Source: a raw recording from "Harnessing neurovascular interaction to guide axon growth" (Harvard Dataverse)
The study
The authors grow microvessels of human brain endothelial cells (hCMEC/D3, unlabelled) and GFP-labelled human brain pericytes in a collagen/hyaluronan gel inside a microfluidic device, and test their alignment, barrier function and relation to axons. No neurons are described in this assay.

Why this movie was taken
It is one of several stage positions recorded in the barrier assay, in which 4-kDa FITC-dextran is perfused through the gel, outside the vessels. It is inferred to be a May 2017 pilot, about day 6; culture condition is unknown and no thrombin is mentioned for it. Cells and dye are inferred from the paper. One confocal plane; grey is 488 nm fluorescence, showing GFP and dextran together. Dye-excluding cells or lumens would look dark; a field need not contain a lumen. 1.24 µm/pixel, 205 frames, 0 to 132.8 min, 30 s steps (about 40 s from frame 129), files joined across pauses. Pump rate: unknown at first, 1 µL/min from frame 68, 3 µL/min from frame 129. Perfusion onset is unrecorded. Fixed contrast, gamma 0.7; the detector can saturate, hiding detail. Unregistered; view shifts at frames 127, 128, 195, 196 and 205, and horizontal seams, are artefacts.

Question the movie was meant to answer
How does fluorescence change over time in the gel and inside cells or any lumens during dextran perfusion?

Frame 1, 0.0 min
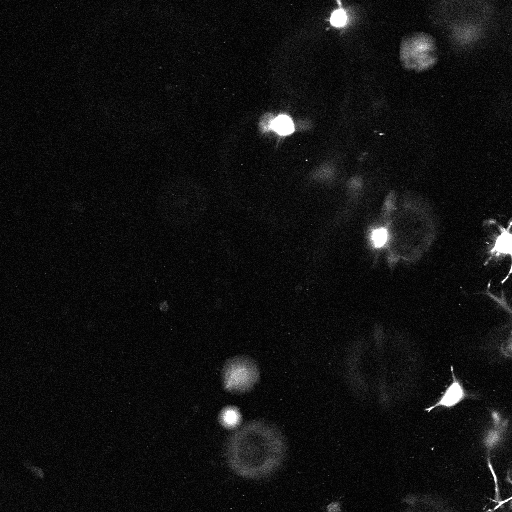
This is a three-dimensional co-culture of human brain endothelial cells and pericytes in a collagen/hyaluronan gel. In brain capillaries, endothelial cells joined by tight junctions line the lumen and restrict passage even of small solutes, while pericytes sit on the outer wall, extend processes along it and help maintain that barrier. The experiment delivers 4-kDa dextran from the gel side. So small a tracer should spread readily through the hydrated matrix, but intact cell membranes should exclude it, and a sealed lumen should fill late or slowly. A lumen could also fill through an open end, so filling alone would not prove junctional leak.

At this moment the gel is nearly black, so little detectable dextran has reached this plane, and the signal comes mainly from cells, presumably GFP pericytes. Several are compact and rounded with short or few processes, while those along one side of the field extend branched arms into the matrix, as spread, matrix-attached cells do. Saturated cell bodies hide any internal detail. The faint discs and rings are probably cells above or below focus, and I would not read the rings as vessels. The unlabelled endothelium cannot be seen yet; dextran in the surrounding gel would be needed to reveal it as dark, dye-free shapes.

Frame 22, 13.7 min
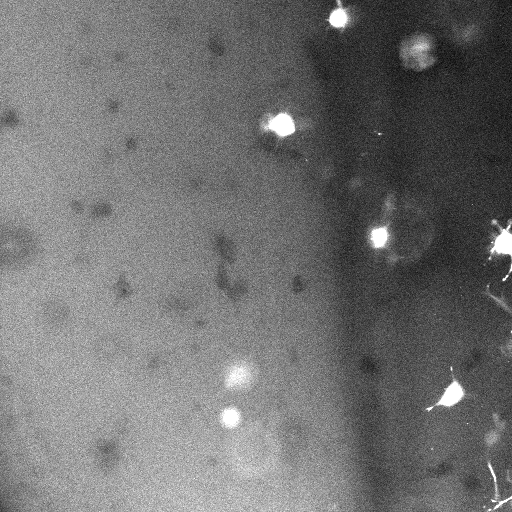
Dextran has reached this plane and is filling the space around the cells. The rise is very faint from about 4 min and steep from about 8 min, first on the side away from the branched pericytes. There the dye initially falls off smoothly from that side's far margin toward the middle, and this gradient has since become much shallower. A graded advance of that kind fits dye arriving from the far margin by flow, diffusion or both. The opposite side rises later and less.

The dye now reveals unlabelled bodies as dark patches, some isolated and some in a short irregular chain. They are probably endothelial cells whose membranes exclude dextran, though GFP-negative pericytes or debris are possible. None shows a clear continuous wall and cavity, so I would not call the chain a lumen.

Unlike the advancing gradient, the boundary between the bright and dim regions stays fixed to within several micrometres, edged by a darker band. This suggests a physical interface, such as a gel or channel edge, so the bright side may not all be gel. A cell layer or optical shadow also remains possible. The pericyte bodies hold position and outline.

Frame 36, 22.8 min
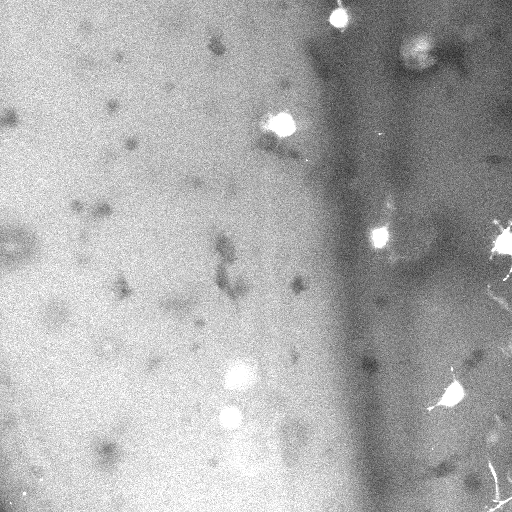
Dextran keeps accumulating around the cells on both sides of the boundary, smoothly and without an abrupt step, so supply still outpaces loss. The side that filled first remains brighter and is nearing detector saturation in places, so further rises there will be under-read. Around the branched pericytes, the dye is now strong enough to reveal additional dark bodies, one beside the out-of-focus cell. They were probably present already and lacked only contrast.

The unlabelled body touching one rounded pericyte stands out better as an elongated, lobed shape. It could be endothelium in contact with a pericyte, but overlap in depth is possible. It and the chain show no obvious filling, consistent with dye-excluding membranes; neither shows a resolvable lumen.

The boundary band brightens but stays darker than both flanks. One-way diffusion across it would give a steady decline, so an interface, shadow or dye-poor structure with another dye route around it fits better. A lumen is not excluded. Pericyte bodies stay put; faint processes fade mainly against the rising background.

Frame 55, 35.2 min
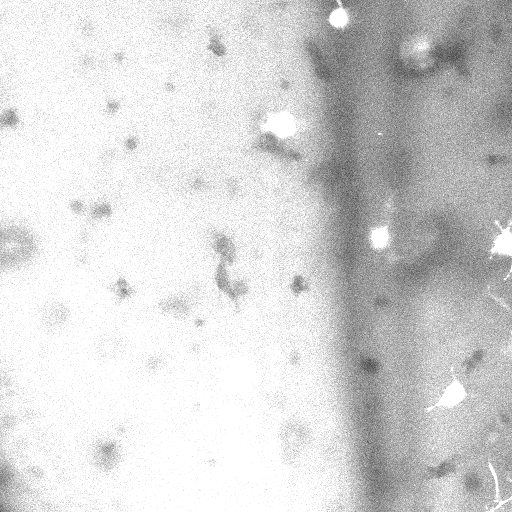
Dextran goes on loading the matrix on both sides of the boundary, and none of the unlabelled bodies visibly fills to match its surroundings. On the side that filled first, about half of the dye signal has reached the detector's ceiling, so its apparent levelling is no evidence of equilibrium. Nothing shows that the two neighbouring rounded pericytes there have died or left; their GFP simply no longer stands out from saturated dextran.

The chain and the lobed body beside the other rounded pericyte keep their outlines, consistent with membranes still excluding dye. Their interiors have brightened somewhat, probably from dextran above and below them within the optical section, though slow uptake cannot be excluded.

Around the branched pericytes, dye is still below saturation and rises more gradually, sharpening the dark bodies and a broad curved dye-poor zone near the compact pericyte. That zone could be out-of-focus cells or a vessel segment, but it has no resolvable wall. The boundary band stays fixed and darker than either flank, further supporting a structure or shadow over a moving diffusion front.

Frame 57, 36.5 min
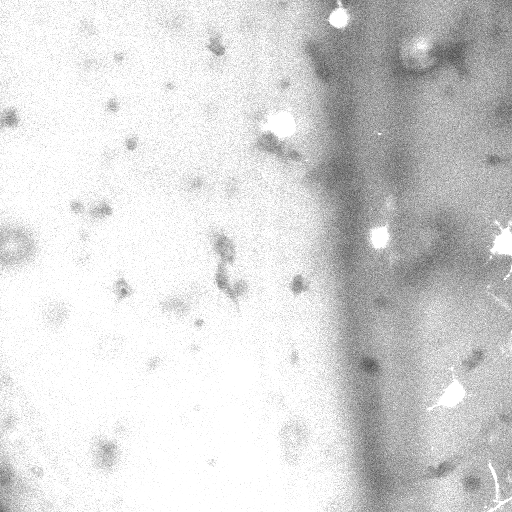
Little changed in the cells or dextran over this minute: the pericytes, unlabelled bodies and boundary end where they began. A brief view at 35.8 min appears to be another depth, because many cells changed shape together and then returned. Its dimmer dye is therefore not dextran washing out, and its altered pericytes did not move.

That depth helps with identity. The blurred disc beside the dark body on the slower-filling side sharpens into a compact round bright cell, and a second bright cell appears where the faint ring beside the compact pericyte has been. Both are therefore out-of-focus cells, presumably pericytes, not vessels, and the curved dye-poor zone runs around the second one, which weakens a vessel reading there. The chain persists as two oval dark bodies, so it has thickness and still excludes dye, with no resolved lumen.

The boundary broadens at that depth and the dye-poor area beside it extends farther. This probably reflects a sloping interface or thick structure, although scattering or shadow could contribute. It remains unclear whether cells form any part of it.

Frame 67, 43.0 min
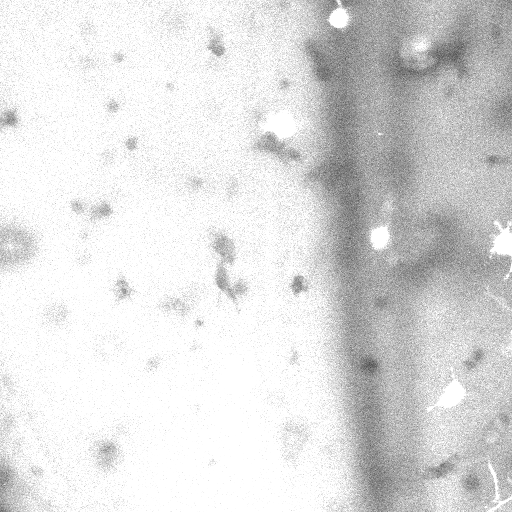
Dextran keeps loading the matrix slowly and smoothly over these 5 min, most visibly around the branched pericytes, where the detector still has range. Supply therefore still slightly exceeds loss there; on the first-filled side, saturation hides whether dye is still accumulating.

The unlabelled bodies near the branched pericytes stay distinct as the surrounding dye brightens, as expected if intact membranes exclude dextran. The chain and the lobed body also persist, though their margins look paler. Dye above and below them, with clipping of the brighter surroundings, probably explains this better than uptake. No lumen visibly fills.

The boundary band does not advance, and a fainter dye-poor band runs roughly parallel to it, with the compact pericyte between them. The pair could be two edges or depths of one sloping interface, or its shadow. Two vessel walls are possible, but the bands are broad and blurred, with no resolved endothelial lining. The pericytes show no clear migration or arm retraction.

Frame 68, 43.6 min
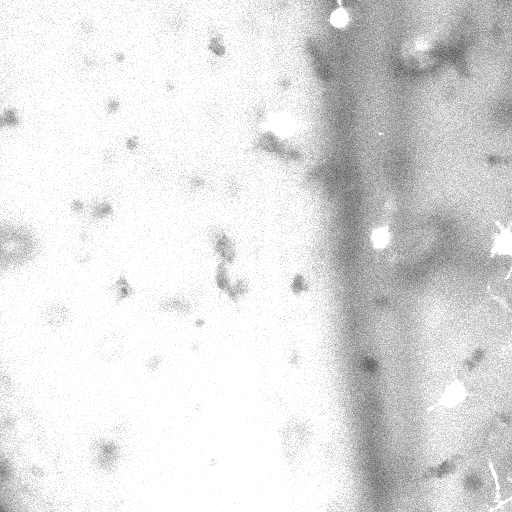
Dextran goes on loading the matrix across a gap in the recording: about 5 min separate these two neighbouring frames, not half a minute. Around the branched pericytes the dye is clearly brighter after the gap, by about what the earlier slow rise predicts, and both dye-poor bands gain too. Loading therefore neither surges nor stalls as the recorded pump setting becomes 1 µL/min.

The pericytes and unlabelled cells show no clear response. Small differences appear together in cells far apart, such as the sharpness of the body beside the out-of-focus pericyte and the thin tail of the chain. A slight focus change is the likelier cause, and I would not read process growth or dye uptake into them.

The angular body beside that pericyte has short projections, as a spread, dye-excluding cell would. It could be endothelium pressed against the pericyte, but overlap in depth is also possible, and no lumen is resolved. Both dye-poor bands stay in place, which still fits a fixed interface or shadow and does not settle whether cells line it.

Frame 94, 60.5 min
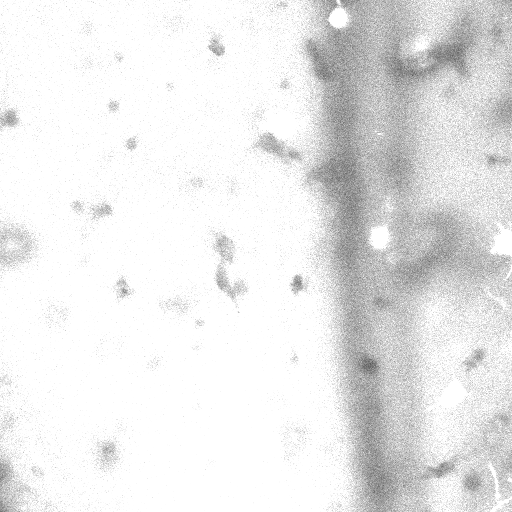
Dextran is still loading the matrix slowly and steadily. Around the branched pericytes the dye rises gradually, so the lower pericyte's body now barely stands out and its arms are nearly lost against it. I read that as lost contrast, not retraction. More of the first-filled side is clipped, so its trend cannot be judged.

The chain, lobed body and angular body keep their positions and main outlines. The angular body's interior brightens only in step with the dye beside it, staying a little over half as bright. Out-of-focus dextran would do this; progressive uptake would raise the fraction. The chain's thin tail is visible again, which fits small focus changes.

Both dye-poor bands brighten slightly without moving. The core of the main band is only about 30 µm wide, and 4-kDa dextran diffuses in water at roughly 150 µm²/s [PMC3821608], so open matrix of that width should equilibrate within a minute or so. Instead the band holds at a nearly constant fraction of the dye on its slower-filling side. That favours shadow or excluded volume over slow diffusion. A cell lining remains unproven, and no lumen can be seen filling.

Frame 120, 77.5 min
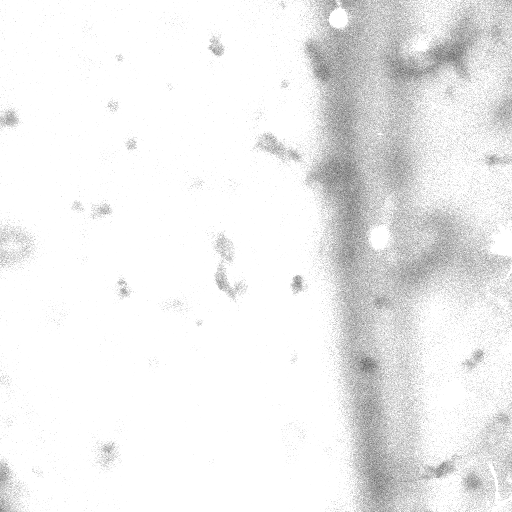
Dextran is still accumulating in the matrix around the branched pericytes, gradually and without a step, with the recorded 1 µL/min perfusion setting unchanged. Delivery therefore still exceeds loss there, but much of this side is now close to the detector ceiling and will soon stop reporting the rise. The first-filled side remains uninformative about further loading.

The lower pericyte's body has vanished into the dye and one fine arm nearby can no longer be followed, while another arm and the compact pericyte stay in place. This fits GFP losing contrast better than retraction or death.

The angular body is the most useful barrier evidence: it remains clearly dark while the dye beside it rises, as expected if its membrane still excludes dextran after prolonged exposure. The chain and lobed body persist too, though clipping makes their margins unreliable. Both dye-poor bands and the curved zone keep their positions, so no front is crossing them. No lumen is resolved, so junctional permeability cannot be judged here.

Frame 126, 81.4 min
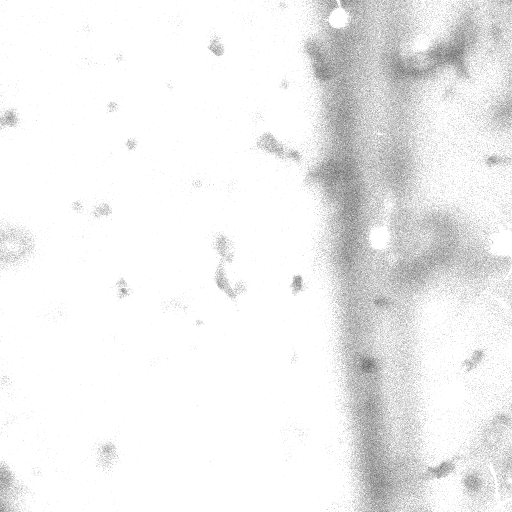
Dextran is still loading the matrix slowly, with no visible response from the cells over these 3 min. The dye-poor bands are still below the detector ceiling, so they are the better gauge here: they do not move, and they gain slightly, with the main band rising at the same slow pace as before. The change is too small to see by eye over so short a time, but it means that supply still exceeds loss and the gel has not equilibrated.

The curved dye-poor zone beside the compact pericyte looks more like a hook around a paler centre, but this look comes and goes along with small changes in other bodies. Slight focus wobble explains that better than cells reshaping or a lumen filling, and the paler centre lies where an out-of-focus pericyte was seen at another depth. The angular body, the chain and the lobed body still exclude dextran relative to their surroundings. The pericyte bodies that remain visible stay put, and the lower pericyte's remaining arm varies only in contrast.

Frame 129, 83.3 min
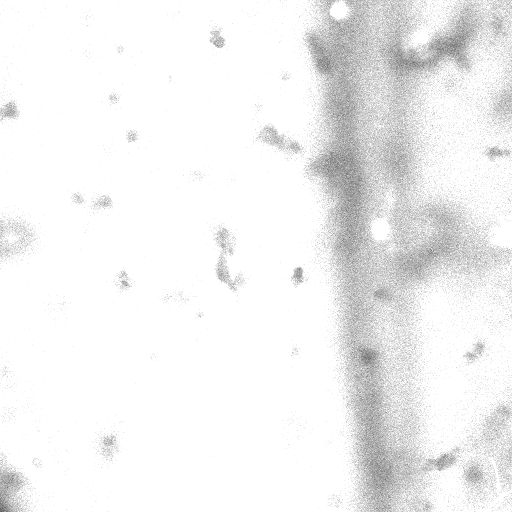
Dextran keeps loading slowly across a pause of almost 9 min between the last two of these frames, after which the recorded pump setting is 3 µL/min. Both dye-poor bands pale a little and more of the branched-pericyte side reaches the detector ceiling, but the gain is no faster than before. The bands keep their spacing. The pericytes and dye-excluding bodies displaced together by about 10 µm, so this is a field shift, not migration.

A brief view at 82.0 min shows another depth of this field: several blurred bodies fall in the same places as in the view at 35.8 min, and a faint ring seen at the start becomes a pericyte in focus. Its dimmer dextran is therefore not washout. That pericyte is spread in the matrix, with two slender processes, the longer about 90 µm, while others are rounder or have short arms. With less detector clipping, many unlabelled bodies clearly remain darker than the surrounding dye, strengthening the case for membrane exclusion late in loading. None resolves as a lumen.

Dye in that view still falls from one side to the other, but across a broad transition instead of paired bands. This favours a sloping interface or shadow over two upright vessel walls.

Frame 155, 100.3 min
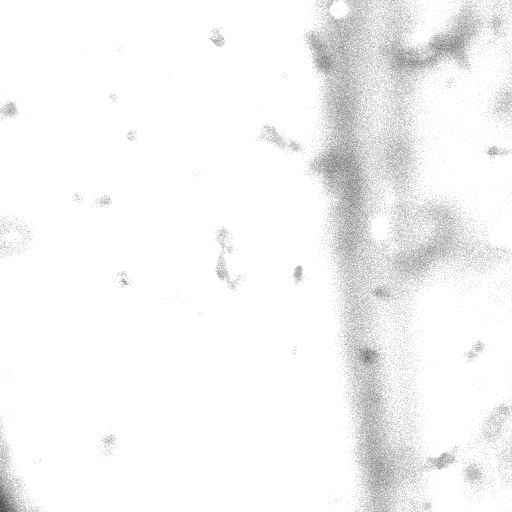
Dextran is still loading slowly around the branched pericytes, at about the same pace as before despite the recorded 3 µL/min setting. More of that matrix is now clipped, and the dye-poor bands and hooked zone pale without shifting. The remaining arm of the lower pericyte fades gradually into this dye, which again fits lost GFP contrast better than retraction.

The angular body stays clearly dark, so its membrane probably still excludes dextran after more than 80 min of exposure. The chain and lobed body persist with paler, eroded margins, as clipping and out-of-focus dye would produce. The hook's paler centre is no evidence of a filling lumen, as it has no resolved wall.

One real change is at the far margin of the first-filled side. A dark body there slides about 35 µm along the edge between 84 and 89 min, mostly in a single minute or so, and has left the field by 95 min, while the nearly black zone beside it spreads along the edge. That is faster than an endothelial cell or pericyte would be expected to crawl, so it was probably carried passively. The darkness and smoothness of the zone suggest a bubble or device edge more than a cell, but a dye-free lumen cut off by the field is possible.

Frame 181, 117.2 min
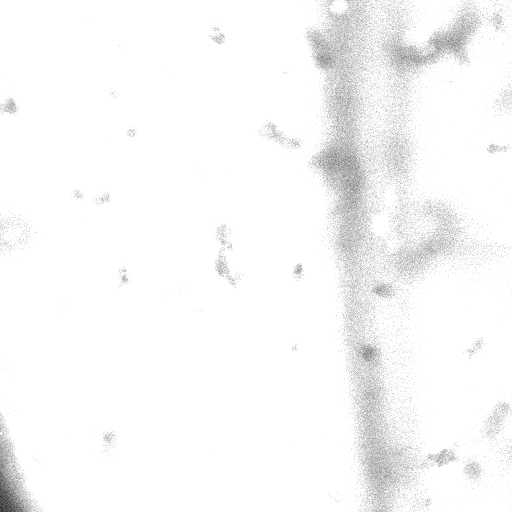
Dextran still loads the matrix, but slowly. The dye-poor bands and hooked zone have paled only a little over about 19 min, and no front crosses them. Small bodies on the first-filled side shrink and fade as clipping and out-of-focus dye erode their edges, so this is not evidence of uptake. The angular body keeps its dark core, consistent with dextran still being excluded after nearly two hours of recording.

A bright streak beside the compact pericyte becomes somewhat easier to follow. It may be one of that cell's processes, but a small dye-excluding body just beyond the hook also looks broader, while the pericyte at the field's edge looks softer. Slow focus drift could explain all three, so I would not claim process growth or spreading. Cells and bands also shift slightly together, so none has clearly migrated.

The nearly black zone at the far margin keeps enlarging slightly, more than that shift seems to explain. A slowly growing bubble or moving device edge remains likelier than a lumen, since no cellular wall is visible.

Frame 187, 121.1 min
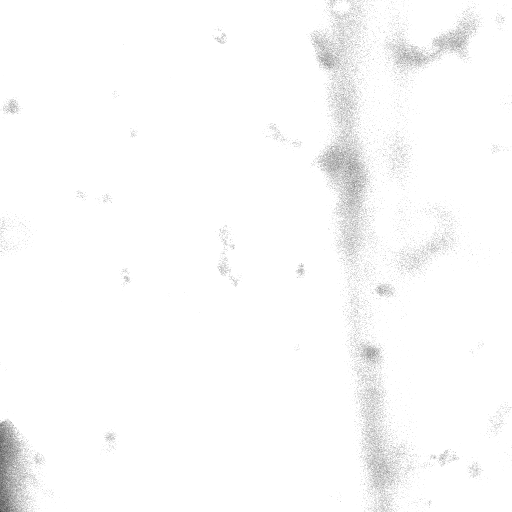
Dextran loading speeds up sharply around the compact pericyte. The hooked zone and both dye-poor bands pale at several times their earlier pace, from about 118.5 min, and gain about as much in these 4 min as in the previous 19. The recorded pump setting does not change, but this is probably a real rise in delivery, not brighter illumination: two other positions in the same device surge in the same minutes while a third has scarcely begun to rise. The compact pericyte sinks into the rising dye, which again fits lost GFP contrast, not death. The angular body and the darkest small bodies still exclude dextran. The hook lacks a resolved wall, so its paling does not show a leaking lumen.

The black zone at the far margin begins to widen as the paling starts, spreads obliquely by 120.4 min, then within one frame becomes shorter, rounded and paler inside, with a small body at its edge. Such abrupt reshaping favours a moving bubble or meniscus over a vessel. Because distant positions load faster too, a device-wide change in flow probably moved the bubble and delivered the dye; a local bubble alone would not easily explain it.

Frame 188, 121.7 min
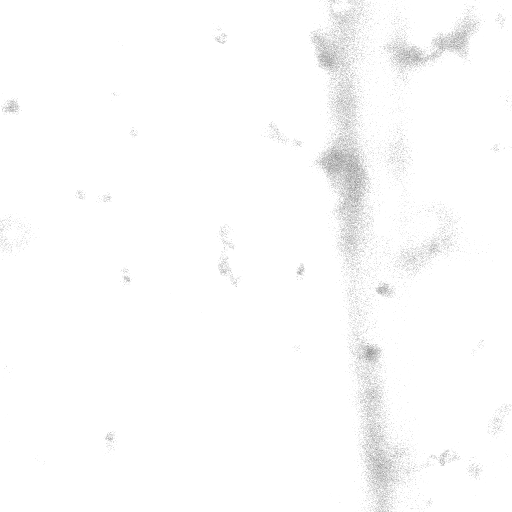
Something non-cellular has probably cleared from the far margin of the first-filled side. The nearly black zone, already abruptly reshaped since 120.4 min, vanishes between two frames, and signal at the detector's ceiling takes its place. A bubble or meniscus moving away, either letting dextran-laden fluid in or lifting a shadow, fits such a fast, complete change. A dye-free lumen filling through leaky junctions should have brightened progressively and left a wall, so this is not evidence of barrier failure, though clipping would hide any remaining gradient.

The small body at the zone's edge leaves only a faint trace, in the same place where a faint body lay before the zone widened. It is probably still there, having looked darker under the zone's shadow.

The other cells do not respond: the angular body, the chain and the small bodies stay put and still exclude dextran. The bands and hook pale only marginally. They are close to the detector's ceiling, so this says little about delivery; at other positions in the device with more range, dextran is still climbing fast.

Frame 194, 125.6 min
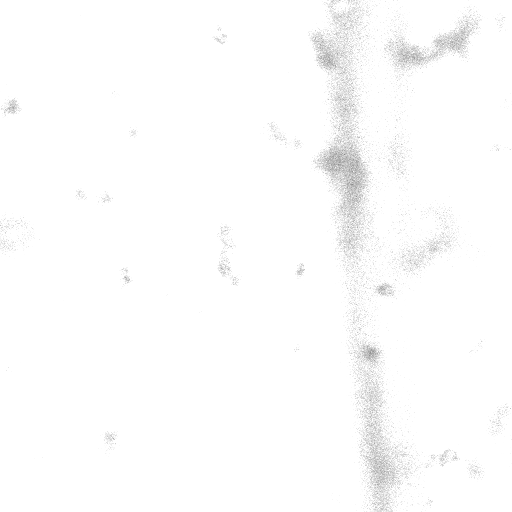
Dextran loading around the cells is now at most very slow, and the cells show no clear response. The fainter dye-poor band and the hook near the compact pericyte pale slightly, while the main band holds its place and darkness with no front crossing it. The brief acceleration before 121 min has therefore not continued.

The angular body keeps its dark lobes, as expected if membranes still exclude dextran. The bridge between its lobes looks broader, while the chain's thin tail and some small bodies lose contrast. A slight focus change plus clipping explains these opposite changes better than cell spreading or dye uptake.

The dark zone that cleared from the far margin does not return, so its loss was more than a momentary focus or illumination change. That still fits a departed bubble or meniscus. With the fluid there saturated and no lumen resolved, junctional permeability remains untested.

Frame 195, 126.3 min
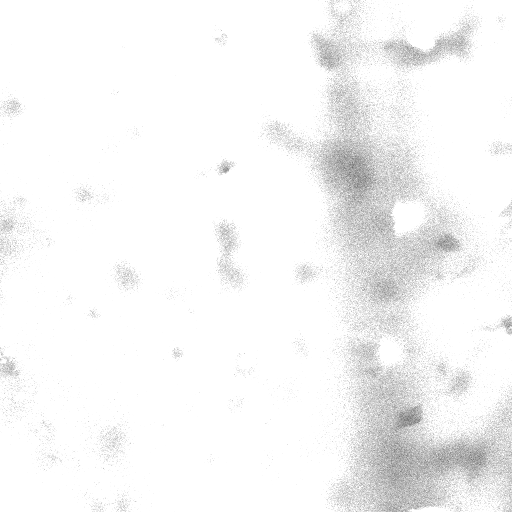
The view has probably jumped to another depth, close to the one glimpsed at 35.8 min: cells across the field changed focus and shape together within a frame, so the dimmer dextran is not washout and the cells have not remodelled.

The plane is informative because dye near the boundary is less clipped. The disc beside the angular body again sharpens into a bright cell, with the angular body curving around its edge as a dark arc. Seeing both at one depth makes close contact more plausible, without proving it. Two more bright bodies stand out within the dye-poor zone, where faint out-of-focus rings lay at the start, so they are presumably pericytes. They still outshine the dye after two hours, but GFP and dextran share this channel, so brightness alone cannot show that their membranes are intact. The angular body and the chain, now two blurred ovals, still exclude dextran.

The dye-poor zone is wider and branches sideways. Cells within or overlapping it make a solid device wall less likely at this depth, and favour shaded or poorly supplied gel along a sloping interface. A vessel is possible, but I see no endothelial lining, so barrier permeability remains untested.

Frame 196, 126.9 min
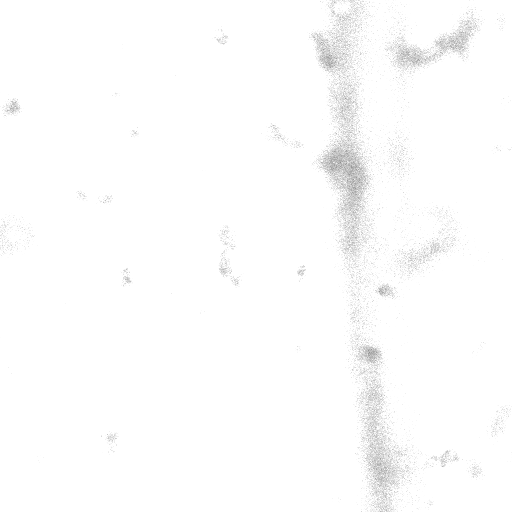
The view has probably returned to the usual depth, so the abrupt narrowing of the dye-poor zone is not dextran rushing in. The angular body regains its two bridged lobes, the chain its thin tail, and the main boundary band its earlier course all within this one frame, which cells could not remodel together to produce. These dye-excluding bodies remain visible where clipping allows, so there is no sign of sudden membrane failure.

The bright disc and the two bright bodies are no longer distinguishable, as expected for cells out of focus against saturated dextran; this does not indicate death. One bright body lay at the hook's pale centre, so light from it may contribute to that centre, further weakening a lumen reading.

The depth difference still favours a sloping interface or shadow, and no endothelial lining is resolved.

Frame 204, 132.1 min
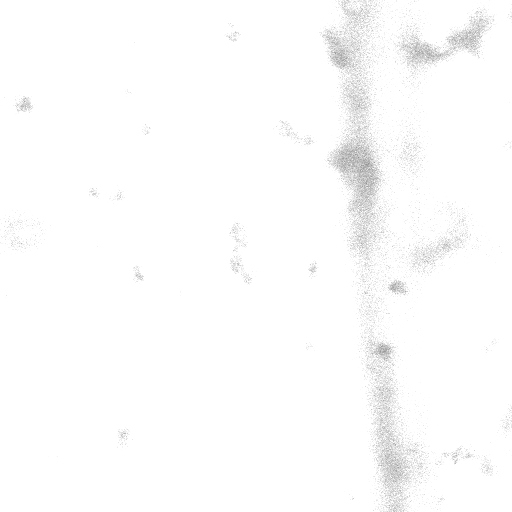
Dextran is close to steady in the parts of this plane that can still be measured. The main boundary band, the fainter band beside it and the hooked zone keep their darkness over 5 to 6 min, and no front crosses them. Clipping hides any further loading elsewhere in the field, but two other positions in the device, one of them mostly unclipped, have also levelled off by now, so supply and loss are probably near balance more widely.

The angular body stays dark, still consistent with its membrane excluding dextran. Its bridge looks thinner and one lobe more pointed, while the chain's outline breaks up slightly; small focus changes explain this better than cells remodelling. Cells and bands drift together by about 15 µm, so nothing has clearly migrated.

A steady level is not the same as an even one: the bands remain darker than the gel beside them although loading has stopped. Slow diffusion into them would still be closing that gap, so shadow or excluded volume fits better. Without a resolved lumen, this field cannot test the endothelial barrier.

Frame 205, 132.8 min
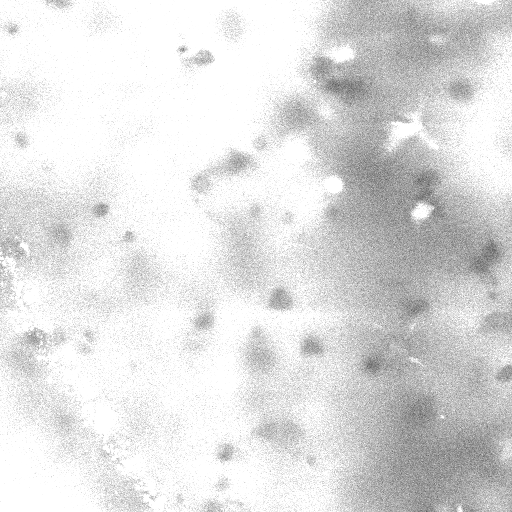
The cells and dextran almost certainly did not change this much in one frame. The view has jumped to another depth of the same field, very near the one glimpsed at 82.0 min: dark bodies across the field recur in the same arrangement, displaced together by about 25 µm. The dimmer dye is therefore not washout. Compared with that earlier view, the gel here is brighter, so dextran did load at this depth over the last hour.

With less clipping, many unlabelled bodies stay darker than the surrounding dye after more than two hours, and most are not far from the contrast they had at 82.0 min, as intact membranes excluding dextran would give. Some have paled slightly, so slow uptake or a small depth difference cannot be excluded. They are separate or in short clusters that have kept their places, with no continuous wall around a cavity, so any endothelium here has not visibly formed a tube. A branched cell, blurred at 82.0 min and sharp now, and a few compact ones outshine the dextran, which suggests pericyte GFP but does not prove it. Two of them touch or overlap dark bodies, possibly pericyte–endothelial contacts.

Dye-poor gel forms a broad, uneven zone here, not paired bands, which weakens a two-walled vessel reading. Overall, this recording shows matrix loading and cellular exclusion, but cannot measure vessel permeability.

